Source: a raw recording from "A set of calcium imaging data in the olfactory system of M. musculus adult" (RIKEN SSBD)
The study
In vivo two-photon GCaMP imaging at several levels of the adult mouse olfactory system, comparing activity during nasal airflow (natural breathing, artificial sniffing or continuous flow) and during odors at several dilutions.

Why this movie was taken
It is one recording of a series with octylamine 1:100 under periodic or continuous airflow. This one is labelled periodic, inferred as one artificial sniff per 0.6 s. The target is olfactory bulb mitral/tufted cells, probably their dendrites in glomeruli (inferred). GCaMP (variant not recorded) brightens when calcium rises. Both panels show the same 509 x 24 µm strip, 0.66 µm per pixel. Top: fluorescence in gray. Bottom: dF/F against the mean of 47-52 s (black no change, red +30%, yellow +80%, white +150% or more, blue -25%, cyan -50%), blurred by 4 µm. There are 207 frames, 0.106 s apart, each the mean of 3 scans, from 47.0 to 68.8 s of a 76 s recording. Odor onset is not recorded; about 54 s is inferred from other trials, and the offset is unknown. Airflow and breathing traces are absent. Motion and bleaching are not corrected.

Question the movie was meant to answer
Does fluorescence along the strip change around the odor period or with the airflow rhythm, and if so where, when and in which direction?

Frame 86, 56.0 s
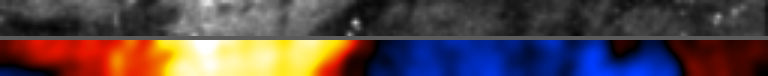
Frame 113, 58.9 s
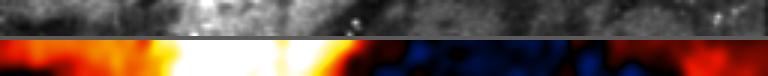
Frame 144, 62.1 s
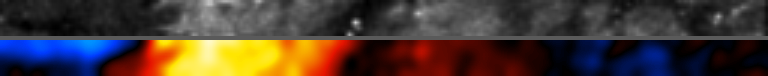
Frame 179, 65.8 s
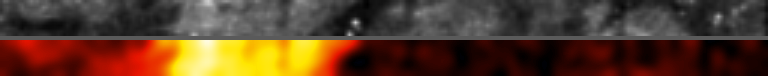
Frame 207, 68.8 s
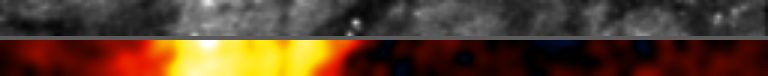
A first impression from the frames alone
The late dips do not shrink when the right-hand neighbours' peaks shrink. Seen: the stretch is lowest around 61.1-61.8 s, when the right-hand rebound peaks reach about 50% and 35%. By 65.8 s those peaks are only about 5%, yet the stretch still falls from 130-150% or more to roughly 85%. Inference: if the right-hand neuropil caused the dips by lateral inhibition, they should weaken with it. The mismatch favours each air pulse briefly thinning residual odor, inhibition from the recovering far left tuft or unseen glomeruli, or feedback within the glomerulus. This weakens one mechanism proposed in the notes.

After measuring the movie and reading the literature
After-odor dips deepen while neighbors' air pulses shrink
In two of two recordings, one patch of a mouse's olfactory bulb glows again after an odor ends and dims with every puff of air, and these dims deepen over about six seconds while the neighbors' responses to the same puffs stay flat or shrink; why is not known.

The tests that would settle the cause, blocking inhibition and imaging the sensory axons, cannot be done on these files. What can be settled is the observation, and it holds in 2 of 2 periodic movies, apparently of the same patch.

As the odor ends near 60.6 s the stretch left of the puncta collapses, then glows again over several seconds. The air rhythm on this glow is upside down: each pulse that brightens the right-hand neuropil accompanies dimming of the stretch, although all brightened together during odor. Over 10 cycles per movie, dips deepen from about 0.10 to 0.17-0.19 units, while the near right-hand pulse falls 20-31% and the far one about a tenth. The dip as a fraction of its own peak also rises. In the continuous-airflow movie the glow has no detectable dips, though the same fit finds the odor rhythm easily.

Raw processing is unlikely to make this. Each frame averages 3 scans (0.106 s), which blunts peaks and dips but samples each cycle more than five times and cannot turn one region's phase over. The strip is one optical plane, so scattered light or drift out of view is possible, yet the reversal ends at the patch borders. Display gamma was undone and clipping avoided. The excerpt stops at 68.8 s, so the end of the glow is unseen.

For mechanism, the reader's inference is partly right. Dips graded directly by right-hand activity predict the opposite trend. But right-hand pulses change little after 62.5 s, slow drift dominates, and with drift removed the correlations disagree between movies (-0.29, +0.43). The biggest right-hand pulse, at 61.0 s, does accompany a fall of the stretch, which is probably the odor response collapsing. Lateral inhibition is weakened, not excluded.

The reader's alternatives fare unequally. The far left tuft rises 74-85 ms after the stretch starts its steepest fall, so it is too late. Thinning of residual odor fits poorly with the large smooth glow under steady air, but that is one trial at unknown flow. Pulse-locked inhibition within the glomerulus or from unseen ones, or loss of sensory input, stays open; glutamate imaging elsewhere favors input. A late excitatory response to residual odor would look the same in a periodic signal; the stretch's gradual phase advance speaks mildly against it.

My best reading, at 45%, is a tonic after-odor drive cut at each air pulse. A merely proportional cut is not enough, because the fraction grows. Air-locked suppression in clean air is already published. The after-odor reversal of a whole patch was not found in what I read, but the likely source paper could not be opened and may show it. Single air pulses at varied intervals during continuous flow would separate dips from late peaks.

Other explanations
1. Lateral inhibition graded by the visible right-hand tissue, about 15%. Against: dips and fractional dips rise as near-right pulses fall 20-31% (2 of 2 movies). For: timing coincides within about 20 ms; the detrended correlation in movie 35 is positive (+0.43); the 61.0 s fall accompanies the largest right-hand pulse. The test is weak since right-hand pulses change little after 62.5 s, and inhibition that saturates, or recovers from depression, is not excluded.

2. Inhibition from the recovering far left tuft, about 7%. For: recovery parallels dip depth (+0.90, +0.83). Against: its steepest rise follows the stretch's fall by 85 ms (51 to 105) and 74 ms (31 to 118), in 2 of 2 movies. Calcium kinetics could differ between regions, so this is strong but not final.

3. Each air pulse thins residual odor, about 13%. Against: steady airflow gave the largest glow relative to odor (1 movie). Flow rates are unknown, so not excluded.

4. A delayed excitatory response to residual odor, 250-300 ms late, about 17%. For: a periodic signal cannot separate a late peak from a dip. Against: the stretch's phase moves earlier relative to all three neighbors, by 12-14 degrees against near right, 15-20 against far right, 28-36 against far left (all intervals exclude zero, 2 of 2 movies), whereas fading odor should delay it. If the residual drive grows, this objection fails.

5. Artefact, about 3%: see observation details.

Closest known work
Nearest, PMC6597857 (opened passages): under artificial inhalation with GCaMP6f, mitral and tufted cells show phasic suppression at each inhalation, even of clean air (21 of 231 superficial tufted, 2 of 89 mitral cells), visible only with enough ongoing activity. Same: air-locked dips on a standing signal. What is left as new: a whole patch that switches from in-phase to antiphase on a late after-odor glow, with dips that deepen without the visible neighbors' pulses growing.

PMC8059884 (opened passages): prolonged and tonic glutamate input after odor; calcium suppression nearly always matched by glutamate suppression, little evidence for lateral or feedforward inhibition. Same: supports an input-side cause. Differs: no air-locked post-odor dips in the passages read.

PMC7378796 (opened passages): putative tufted cells hyperpolarize just after inhalation. Differs: single-cell recordings, no post-odor reversal in the passages read.

PMC3610170 (opened passages): apparent offset responses with sniff bursts. Here airflow is imposed.

PMC6367436 (opened, beginning): sparse lateral inhibition from a few scattered glomeruli, so unseen ones may act.

PMC3578271 (abstract only): juxtaglomerular cells coding odor offset.

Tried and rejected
- Capped color panel for dip depth: replaced by the gray panel.
- Regression on neighbors as proof of cause: shared drift dominates, detrended signs disagree.
- Far left tuft as driver: right depth trend, too late by 74-85 ms.
- Absolute phase advance of 20-27 degrees: partly rhythm drift; replaced by 12-36 degrees relative to neighbors.
- 'Almost absent' dip at 61.7 s as key evidence: depends on method, demoted.
- Timing of steepest falls in other regions: bootstrap sd often near 200 ms, not used.
- Motion and saturation: not supported.

